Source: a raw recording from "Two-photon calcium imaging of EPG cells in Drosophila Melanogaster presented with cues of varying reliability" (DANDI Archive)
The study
The authors image EPG neurons, the head-direction (compass) cells of the Drosophila central complex, while head-fixed flies walk on an air-supported ball with a bright stripe and/or wind as direction cues. They ask how cue reliability shapes the head-direction signal and how cues are combined and learned.

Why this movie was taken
It is one recording of many, from a block with wind as the only cue, in closed loop (it moves with the fly's own turns), before stripe and wind were paired. Adult female, fly 42, 60D05/GCaMP7f; GCaMP7f brightens with calcium. The protocerebral bridge runs across the frame; each half maps the full circle of directions. Top: fluorescence, mean of 12 planes. Bottom: same view, rise above each pixel's 20th percentile in this clip, more smoothed; leftover brain movement also shows. 183 frames over 59.47 s, about 0.33 s apart, each averaging three volumes; motion-corrected, fixed contrast, possibly rotated or mirrored, scale not recorded. Ball heading (cumulative degrees, sampled every 1.5 s): 0 to -107 by 1.5 s, still to 7.5 s, -28 at 12 s, -59 at 16.5 s, 204 at 19.5 s, 109 at 22.5 s, 172 at 28.5 s, 891 at 34.5 s, then almost constant.

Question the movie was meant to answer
Where along the bridge is EPG activity, and how does it relate over time to the fly's turning with only wind as a cue?

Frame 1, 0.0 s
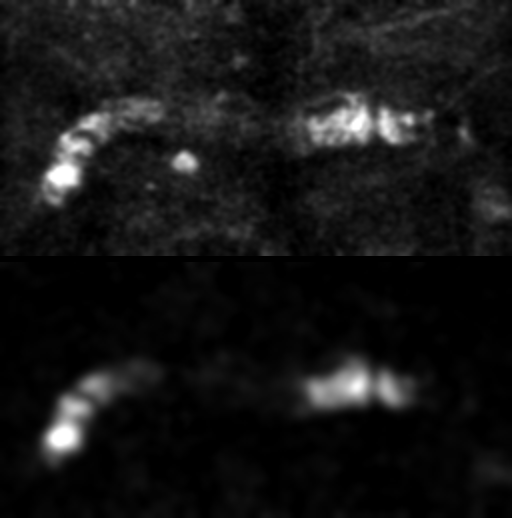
EPG neurons are the fly's compass cells. Their dendrites tile the ellipsoid body ring and their axons end in the glomeruli of the protocerebral bridge, filmed here, where each half holds a full map of direction. From other work, recurrent excitation and broad inhibition (partly through Δ7 neurons in the bridge) confine activity to one bump, PEN neurons shift it when the fly turns, and ring neurons tie it to outside cues, including wind. The experiment asks how well wind alone anchors this bump.

At the start the compass is active, with one bump copy per half. In one arm, GCaMP7f signal peaks near the outer end and fades over neighbouring glomeruli toward the midline. In the other, it fills a few inner glomeruli while the outer ones stay dim. This offset pairing is what the known wiring predicts, since outer glomeruli of one half share directions with inner glomeruli of the other. Both copies stand well above their own low baseline, so these glomeruli must be quieter at other times in the clip. The compact spot below the bridge is missing from the lower panel, so its fluorescence is probably steady.

The ball record has the fly turning about 107° by 1.5 s, so the bump may soon shift.

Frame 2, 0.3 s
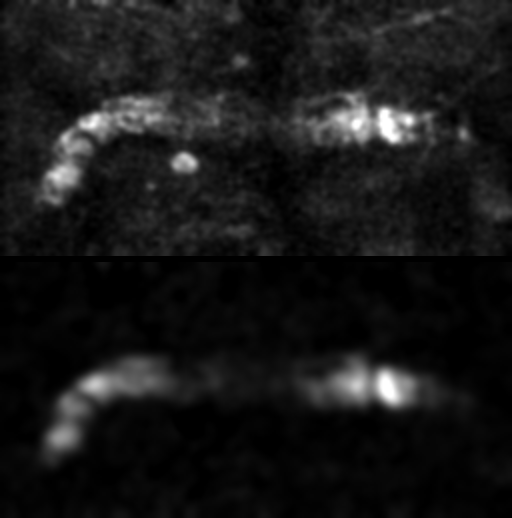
The compass bump is starting to rotate, and both of its copies move together. In the arm that was brightest at its outer end, EPG terminals in that outermost active glomerulus lose much of their GCaMP7f signal, while glomeruli nearer the midline gain. In the other arm, the inner glomeruli fade and the next ones outward brighten into the new peak. One copy moves inward and the other outward, so both travel the same way along the bridge, as expected if the two halves read the same shift around the ellipsoid body ring.

The likely driver is the fly's turn of about 107° by 1.5 s, with PEN neurons of one half pushing activity to neighbouring EPG cells. Wind moving with the turn could also pull the bump, and this frame cannot separate the two. The glomeruli left behind still glow, probably in part because calcium and the indicator decay slowly and each frame averages three volumes, so the broader profile need not mean a less certain heading.

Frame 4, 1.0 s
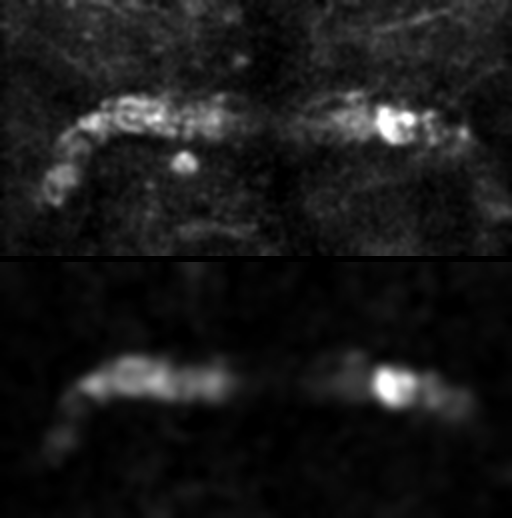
The EPG bump keeps rotating in the same direction, and the compass is handing activity to the next directions on the ring. In the arm that began brightest at its outer end, the outer glomeruli lose most of their GCaMP7f rise step by step, while the middle ones hold and those nearer the midline fill in. In the other arm, the inner glomeruli fade and the outer ones begin to brighten. Its strongest glomerulus stays the same, so there the shift shows mainly in the swap of flanks, perhaps because its signal is near the top of the display range.

This fits the fly still being within its 107° turn, with PEN input probably recruiting EPG cells ahead of the bump while inhibition and loss of drive quiet those behind. The trailing glow shrinks over about 0.7 s, which supports slow calcium and indicator decay as part of the earlier broadening. One bump copy per half persists, so the map is rotating rather than breaking up, although wind's contribution remains unseparated from self-motion.

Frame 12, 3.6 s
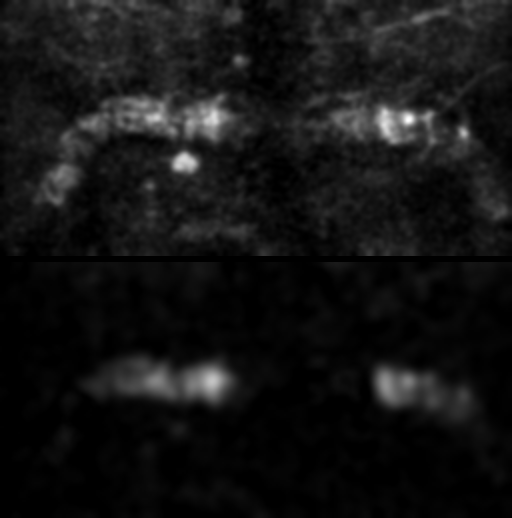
The compass slows and settles as the fly stops turning: the ball heading holds from 1.5 s, and EPG activity no longer sweeps along the bridge. What remains is mostly a fall in amplitude. The glomerulus that dominated one half loses much of its GCaMP7f signal, fastest up to about 2.3 s, while its outer neighbours roughly hold. In the opposite half, the outer glomeruli left behind sink to near baseline.

Indicator decay alone cannot explain everything, because the innermost active glomerulus of that half slowly gains and is its peak by 3.6 s. So the bump probably creeps a little further the same way, through late network settling, a pull from wind or small drift. In other work the EPG bump weakens when flies stand still, probably from reduced movement-related drive, which may contribute here. One copy still persists per half, so recurrent excitation, perhaps helped by wind, is holding a heading without turning.

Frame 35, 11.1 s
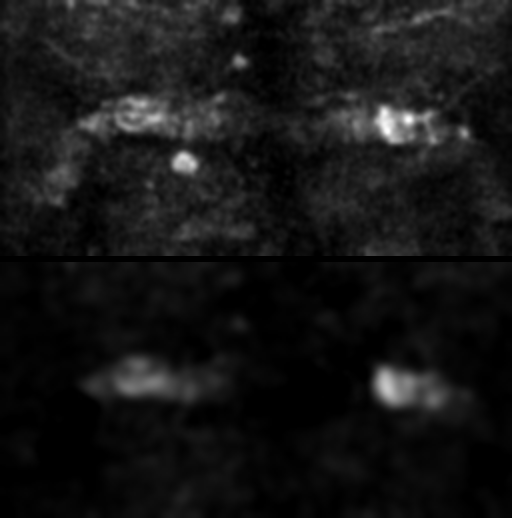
The compass holds its heading for about five seconds while the fly does not turn, then shifts as turning resumes. Up to 8.5 s both bump copies keep nearly the same places as GCaMP7f slowly weakens, most clearly in the leading inner glomerulus of one half. Recurrent excitation is probably sustaining activity with little movement drive, perhaps helped by steady wind.

Between 8.5 and 9.8 s, EPG activity moves outward in that half, where the inner glomerulus fades. In the opposite half, the innermost active glomerulus brightens sharply as its outer neighbours in turn dim. Renewed movement probably restores drive to the network.

This reverses the first sweep, when activity ran inward in the first half and outward in the second. The turn is reversed too: heading rises from -107° at 7.5 s to -50° at 10.5 s and -28° at 12 s. Opposite turns thus give opposite shifts, as PEN-driven integration predicts, although wind moving with the turn could pull the bump the same way. The bump moves only about 35 to 40° by 10.5 s, a little under one glomerulus, for 57° of turning. It may therefore be under-following this slow turn, whereas in the first sweep its shift about matched the 107° turn.

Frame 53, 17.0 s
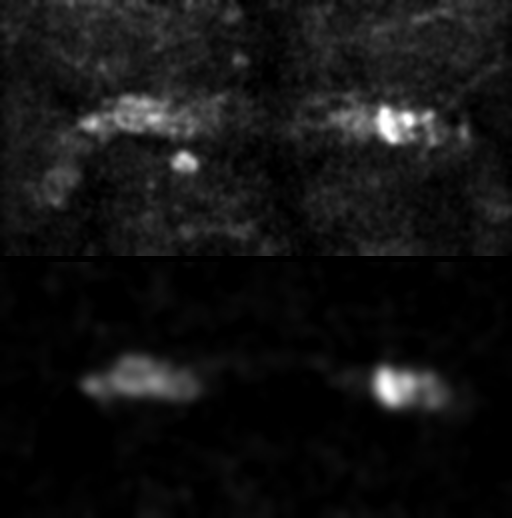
The compass nearly holds its direction through this interval, with only small shifts, well under one glomerulus. EPG terminals keep their peaks in about the same glomeruli in both halves. From about 12 to 16 s, the outer flank of one copy fades as its inner side gains, while in the opposite half the innermost active glomerulus dims relative to its outer neighbours. Both copies thus lean the same way as in the first sweep, by about 17°.

Heading drifts the same way as it did then, falling from -28° at 12 s to -60° at 15 s and holding to 16.5 s. The lean is therefore probably a small turn being followed, at about half its size, rather than network noise, although wind moving with the turn could contribute. By 17.0 s the lean is undone, with the outer flank back, which may be the start of a turn the other way.

The position reached by 9.8 s persists with only this lean, so that shift was not a transient excursion. Activity does not fade as it did during the earlier pause, probably because recurrent excitation receives continued movement or wind drive.

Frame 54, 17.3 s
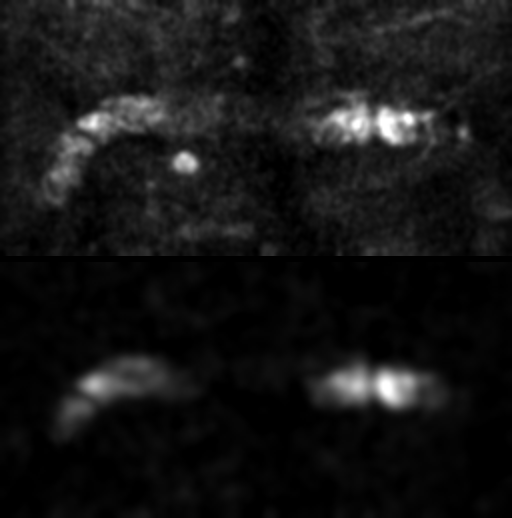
The compass bump has begun a fast rotation, both copies moving together by up to about one glomerulus in a single frame. In one half, EPG terminals on the inner side lose GCaMP7f signal while the outer ones fill in, and the peak moves outward. In the other, the strongest glomerulus stays bright, but its inner neighbour rises from near baseline to almost match it as the outer flank dims.

This reverses the first sweep, when heading fell by 107°. Heading now climbs from -59° at 16.5 s to 138° at 18.0 s and 204° at 19.5 s, so opposite turns give opposite shifts, as turn integration predicts. PEN neurons are probably recruiting EPG cells on the new side. Wind, moving in closed loop, could also pull the bump this way.

The glomeruli left behind still glow, probably through calcium decay and volume averaging, so the broad profile need not mean uncertainty. The smaller shift before 9.8 s went this same way while heading also rose, so the link between turn direction and bump direction has held for every shift so far.

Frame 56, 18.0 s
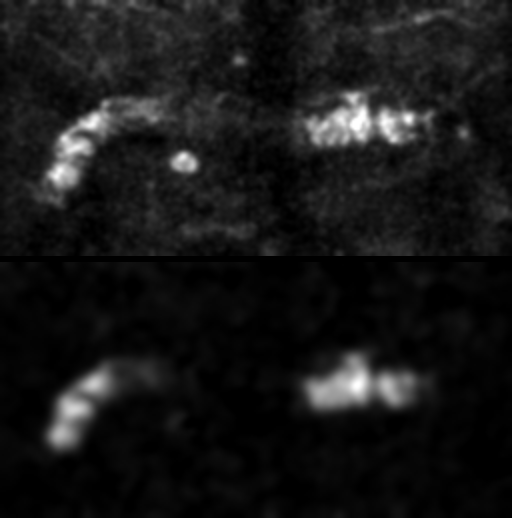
The EPG bump keeps rotating in the direction it took at 17.3 s, and the compass recruits the next directions on the ring. In one half, the outer glomeruli rise in order, the second first and the outermost by 18.0 s, while those nearer the midline sink toward baseline. In the other half, the strongest glomerulus hands the peak to its inner neighbour, which spreads activity further inward. Most of this handover is done by 17.6 s, and movement then slows.

The shift is coordinated and fits the ongoing rise in heading, probably through PEN drive ahead of the bump and inhibition behind it. However, heading has already gone from -59° to 138° by 18.0 s, a turn of 197°, while the bump has advanced only about two glomeruli, roughly 85°, since just before the turn. Calcium lag may hide part of the movement, but the bump is probably under-following the turn.

The bump nears the place it held at 0 s. Newly recruited EPG terminals brighten faster than those behind fade, so calcium decay probably broadens the profile, and wind's share remains unresolved.

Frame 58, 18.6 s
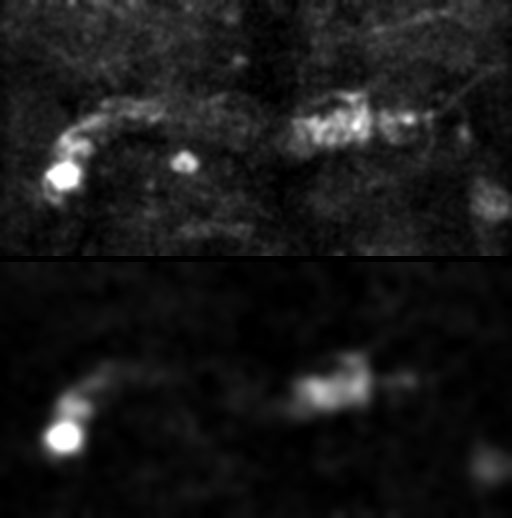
The compass rotates further in the direction it took at 17.3 s, and the bump becomes concentrated rather than only sliding. In one half, EPG terminals in the outermost active glomerulus brighten sharply by 18.3 s and reach the display limit by 18.6 s, as the neighbours toward the midline fade in order. In the opposite half, the outer glomerulus drops toward baseline and the peak creeps inward without a matching gain in amplitude.

A new, weaker GCaMP7f rise appears at the far outer end of that opposite half. This is probably the leading edge of the bump wrapping round the map, because each half covers a full circle, although brain movement could contribute.

The coordinated shift fits the ongoing turn toward 204°, probably through PEN drive. In other work EPG activity rises with turning speed, which may help explain the surge. The trailing glomeruli's loss supports calcium decay in the earlier broad profile. Wind's share remains unresolved.

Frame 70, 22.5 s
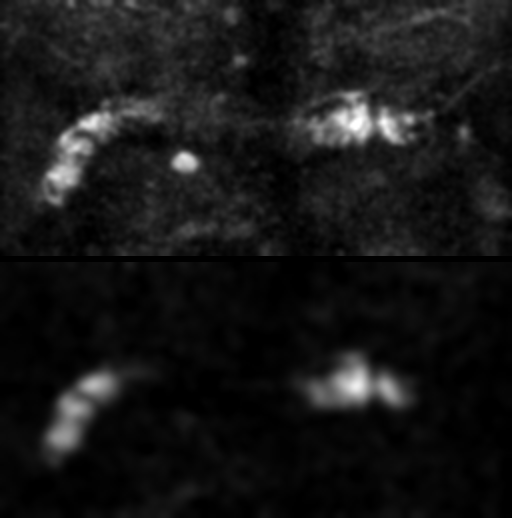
The compass first holds its direction for about two and a half seconds, then rotates back the other way. Until about 21.2 s, EPG terminals in the outermost active glomerulus of one half stay at the display limit and the opposite copy barely moves, while the weak rise at that opposite half's far outer end fades away. By 21.9 s the next glomeruli inward gain GCaMP7f signal in the first half, and by 22.5 s the third leads as the outermost dims. In the other half, the inner glomerulus weakens and an outer one lights up.

This repeats the first sweep's direction, and heading again falls, from 204° at 19.5 s to 143° at 21 s and 109° at 22.5 s. The bump starts late, since 61° of that turn is recorded by 21 s with almost no movement, and it then shifts only about 40°, nearly one glomerulus. PEN-driven turn integration is probably working, with wind's share still hidden, but it captures less than half of the 95° turn. Three similarly bright glomeruli probably reflect calcium lag during movement.

The preceding rise in heading was treated the same way: by 19.5 s the bump had advanced about 135° for a 263° turn. Lag alone cannot explain that shortfall, because the bump then sat still until 21.2 s.

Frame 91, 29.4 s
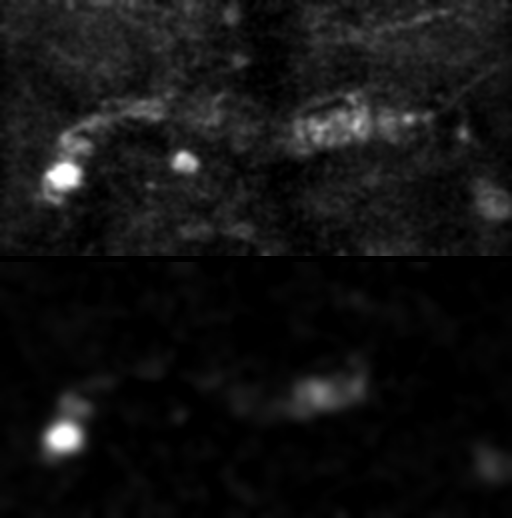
The compass swings back to nearly the direction it held before the last turn, then holds it. The bump waits about a second, and between 23.5 and 24.8 s the outermost active glomerulus of one half surges to the display limit as its inner neighbours fade. In the other half, the outer glomerulus drops toward baseline and activity spreads inward. Both copies move as they did in the 17.3 s turn, and heading again rises, from 109° at 22.5 s to 143° at 25.5 s and 172° by 28.5 s.

The bump thus occupies similar glomeruli at 204° and 172°, about 10° apart. A wind-anchored map could do this, but so could integration that under-follows each turn, since the bump moved only about 40° each way while the fly turned 95° one way and 63° back. PEN drive, wind or both remain possible.

The bump barely moves until 28.1 s. By 29.4 s the trailing flanks weaken, the opposite copy leans inward and that half's far outer end brightens. This end brightens again with the bump here, supporting wrap-around, and may mark the start of the 719° turn recorded by 34.5 s.

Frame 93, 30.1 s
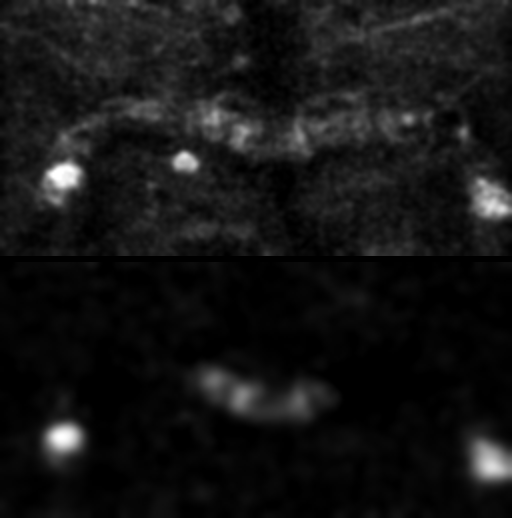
The compass bump is now crossing the ends of its map, so each copy is split between the two ends of its half of the bridge. In the half that held a compact outer peak, EPG terminals in that outermost active glomerulus dim slightly and its inner neighbour goes dark. Two glomeruli near the midline rise together from near baseline, while those between stay quiet. In the opposite half, activity retreats inward as the far outer end brightens steeply.

Because opposite ends of each half represent neighbouring directions, these separate patches are probably one bump per half rather than competing headings. The matching wrap in both halves makes brain movement an unlikely cause of the far-outer signal.

The rotation continues in the direction seen at 17.3 s, fitting the 719° heading rise by 34.5 s. PEN input is probably driving the leading edge. The outermost glomerulus stays bright, so the handover is incomplete or blurred by calcium decay. Wind moving with the turn could contribute too.

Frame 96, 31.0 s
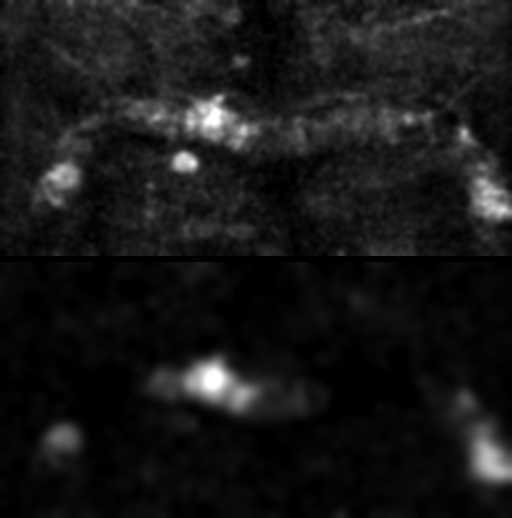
The EPG bump carries on across the ends of the map and starts into the next directions, so the split seen at 30.1 s was a handover within one bump per half. In one half, terminals in the outermost active glomerulus lose over half their GCaMP7f rise by 30.7 s but keep some of it, while the second glomerulus from the midline surges to the display limit and its outer neighbour begins to brighten. In the opposite half, the patch near the midline fades, the far outer end stays strong, and activity starts to spread inward from it.

Most of the shift occurs by 30.7 s, then slows. Its direction fits the rising heading, with PEN drive probably recruiting EPG cells ahead while inhibition and calcium decay clear those behind. The bump advances about 40°, or one glomerulus, in this interval and about 120° since 28.8 s. Heading meanwhile rose from 172° at 28.5 s to 370° at 30 s and 567° at 31.5 s. The bump is therefore already falling behind the turn, by more than calcium lag is likely to explain once its own movement has slowed. Wind's share remains unresolved.

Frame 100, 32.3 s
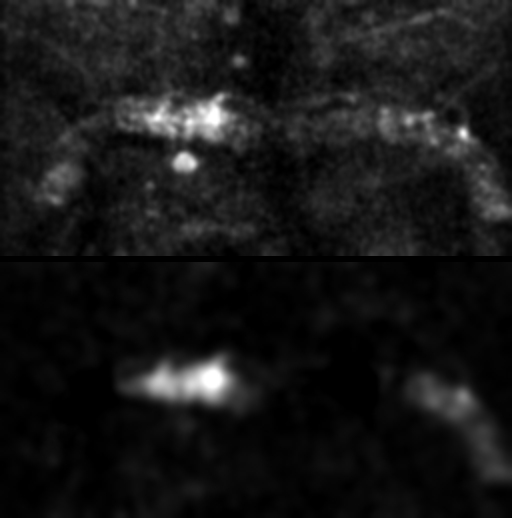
The compass pauses for about 0.7 s, then the EPG bump advances again in the same direction as the rising heading. Until 31.7 s the peaks stay put in both halves, and the outermost glomerulus of one half still keeps part of its GCaMP7f rise. By 32.3 s, in that half, this remnant has emptied, the glomerulus nearest the midline has dimmed and the outer neighbour of the strongest one has brightened almost to match it. In the opposite half, the far outer end loses most of its rise as glomeruli further inward fill in, leaving a weaker, broader copy, as expected mid-handover with slow indicator decay.

The step is about one glomerulus, and PEN drive probably produces it, with wind possibly helping. The pause suggests the turn comes in bouts or the bump follows it unevenly; heading rises by about 200° in every 1.5 s sample here and cannot resolve that.

The pause gives a useful test of wind. At 31.5 s the heading is 567°, the same direction as 207°, yet the bump sits about 110° from where it held at 204°. During this fast turn the bump is therefore not locked to wind direction.

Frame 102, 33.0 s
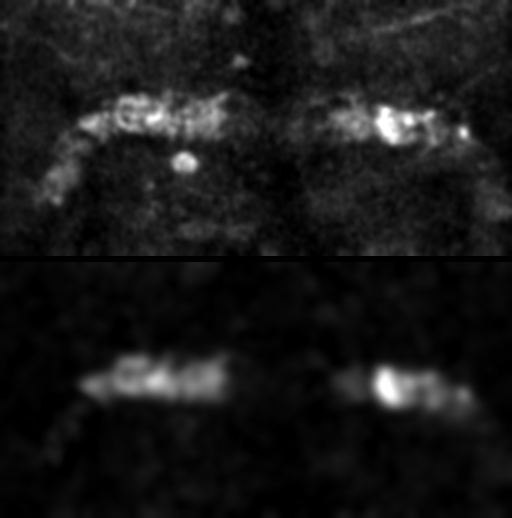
The EPG bump speeds up along the direction it has followed since 29.4 s, so the compass is now in a sustained rotation. In one half, the strong glomerulus near the midline loses much of its GCaMP7f rise, while EPG terminals outward join in order: the next by 32.7 s, and another beyond it by 33.0 s. In the opposite half, the far outer end empties and activity climbs inward. One inner glomerulus rises from near baseline at 32.3 s to the display limit at 33.0 s, and the next toward the midline starts to brighten.

The shift is about 57° in 0.7 s, near 85° per second, while heading rises at about 150° per second between 31.5 and 33 s. PEN-driven integration fits the direction, with wind possibly helping, but not the full size. By 33 s the fly has turned 617° since 28.5 s, leaving only about 100° to come, and the bump has advanced roughly 230°.

The first copy is broad and dim and the second has a sharp leading edge. Calcium lag in both, plus unequal labelling between glomeruli, could explain that without less certain heading.

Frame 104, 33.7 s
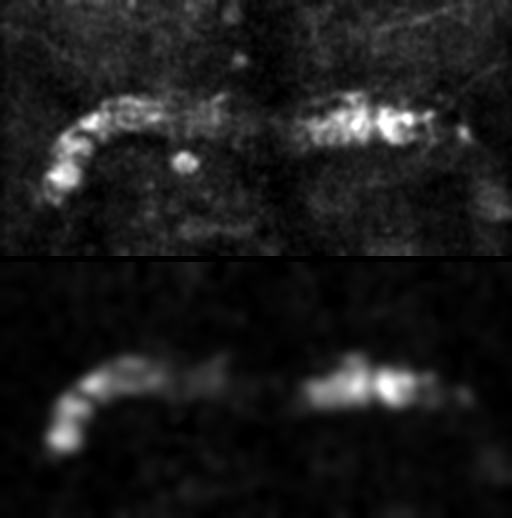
The compass's rotation gets faster, and the EPG bump has nearly completed a circuit of its map since the large turn began. In one half, terminals near the midline fade while the outer glomeruli, close to baseline at 33.0 s, rise weakly by 33.3 s and strongly by 33.7 s, when the outermost active one about matches the brightest. In the opposite half, the strongest glomerulus stays bright, its two neighbours toward the midline brighten in order, and the outer flank dims.

The matched shifts fit continued PEN drive. The bump moves about 75° in 0.7 s, near 115° per second, faster than the heading record, which rises only from 789° at 33 s to 891° at 34.5 s. The bump may be catching up after calcium lag, or a burst of turning may be hidden between samples. The broad copies probably reflect calcium lag and volume averaging.

Both copies approach the places they held before the turn, near the 172° heading. The turn is almost two circuits and most of it is over, so the bump has clearly under-counted it. Since 891° and 172° are nearly the same direction, a bump moving at half the turn's size and a bump pulled in by wind would both end here.

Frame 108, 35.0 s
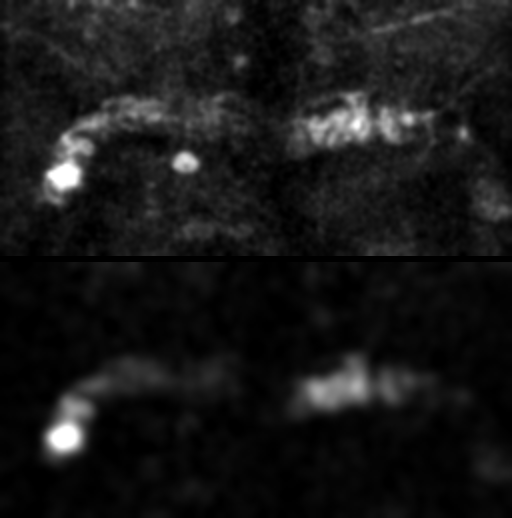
The compass finishes its rotation and settles as the fly's turn ends. By 34.0 s, EPG terminals in the outermost active glomerulus of one half surge to the display limit, and those behind it toward the midline fade until 35.0 s. In the opposite half, the formerly strongest glomerulus loses much of its GCaMP7f rise by 34.0 s, and activity leans inward. After about 34.3 s the peaks stay put while the trailing flanks begin to decay, so the bump sharpens, probably through inhibition, network settling and calcium clearance.

This fits the heading becoming almost constant from 34.5 s. The bump has made about one circuit, some 340°, since 28.5 s against a recorded 719°, so it followed just under half of the turn. That is close to its shares of the 263° turn (about 135°) and of the 95° turn back (about 43°).

It still returns near the place it held at 172°, which is nearly the same direction as 891°. Wind may have helped restore this match, but it is not needed: a steady half gain turns almost two circuits of the fly into almost one circuit of the bump. A bump locked to closed-loop wind should have gone round twice.

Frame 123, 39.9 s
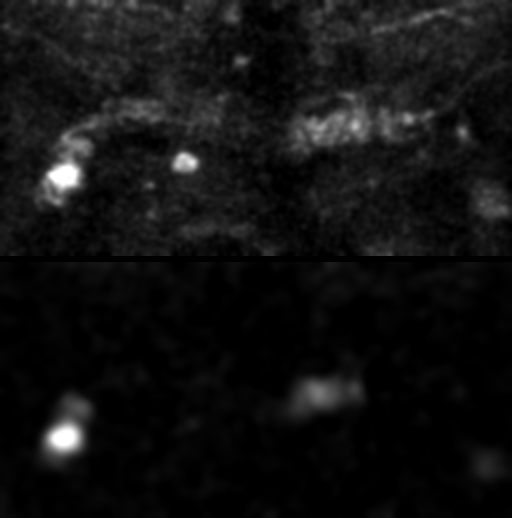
The compass now holds one heading while the fly stands almost without turning, and the bump narrows around it. In one half, EPG terminals in the outermost active glomerulus stay at the display limit while the trail toward the midline falls to baseline by about 38 s, leaving only a weak inner neighbour. In the opposite half, the outer flank disappears over the same time. The remaining copy dims and its centre leans inward by about 30 to 45°, up to one glomerulus, which may be slight settling in the last turn's direction or just uneven decay. A similar creep in the turn's direction followed the first sweep.

Most of the flank glomeruli take about 1.5 to 3 s to lose half their GCaMP7f rise, while glomeruli left behind during the rotations usually lost half in about 0.7 to 1 s. Indicator decay alone is therefore unlikely to explain the slow clearing; lingering flank activity or slower calcium removal probably contributes.

Recurrent excitation, perhaps with steady wind, probably sustains the peak while inhibition suppresses the flanks. Loss of movement drive could explain the dimming, as in the first pause, although saturation would hide a fall in the brightest glomerulus. A still bump cannot separate wind anchoring from internal memory.

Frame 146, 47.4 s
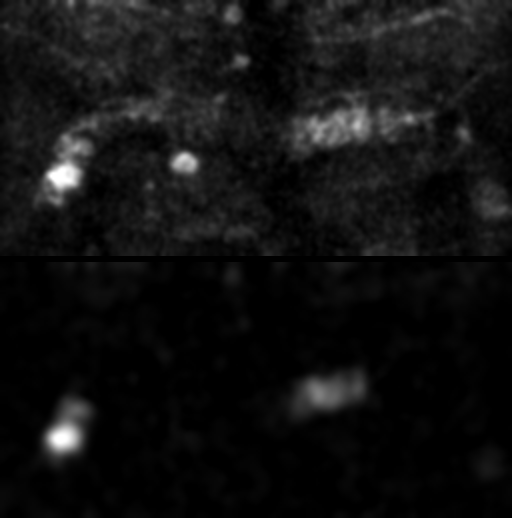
The compass keeps holding the same heading for another 7.5 s while the fly barely turns, so the main result is stability. The EPG peaks stay in the same glomeruli in both halves, with any drift well below one glomerulus, or roughly 45°. The outermost active glomerulus remains dominant, but the part of it at the display limit shrinks slowly, so its GCaMP7f signal is probably falling a little. Its inner neighbour stays about level, and the faint rise at the far outer end of the opposite half fades. The middle of that half only flickers in shape.

This gradual loss resembles the first pause and fits waning movement-related drive, though bleaching could add to it. Activity lasting this long cannot be leftover calcium from the turn, so ongoing input, probably recurrent excitation with or without steady wind, must sustain it. The inward lean I noted at 39.9 s did not continue, which makes slow drift in that direction less likely.

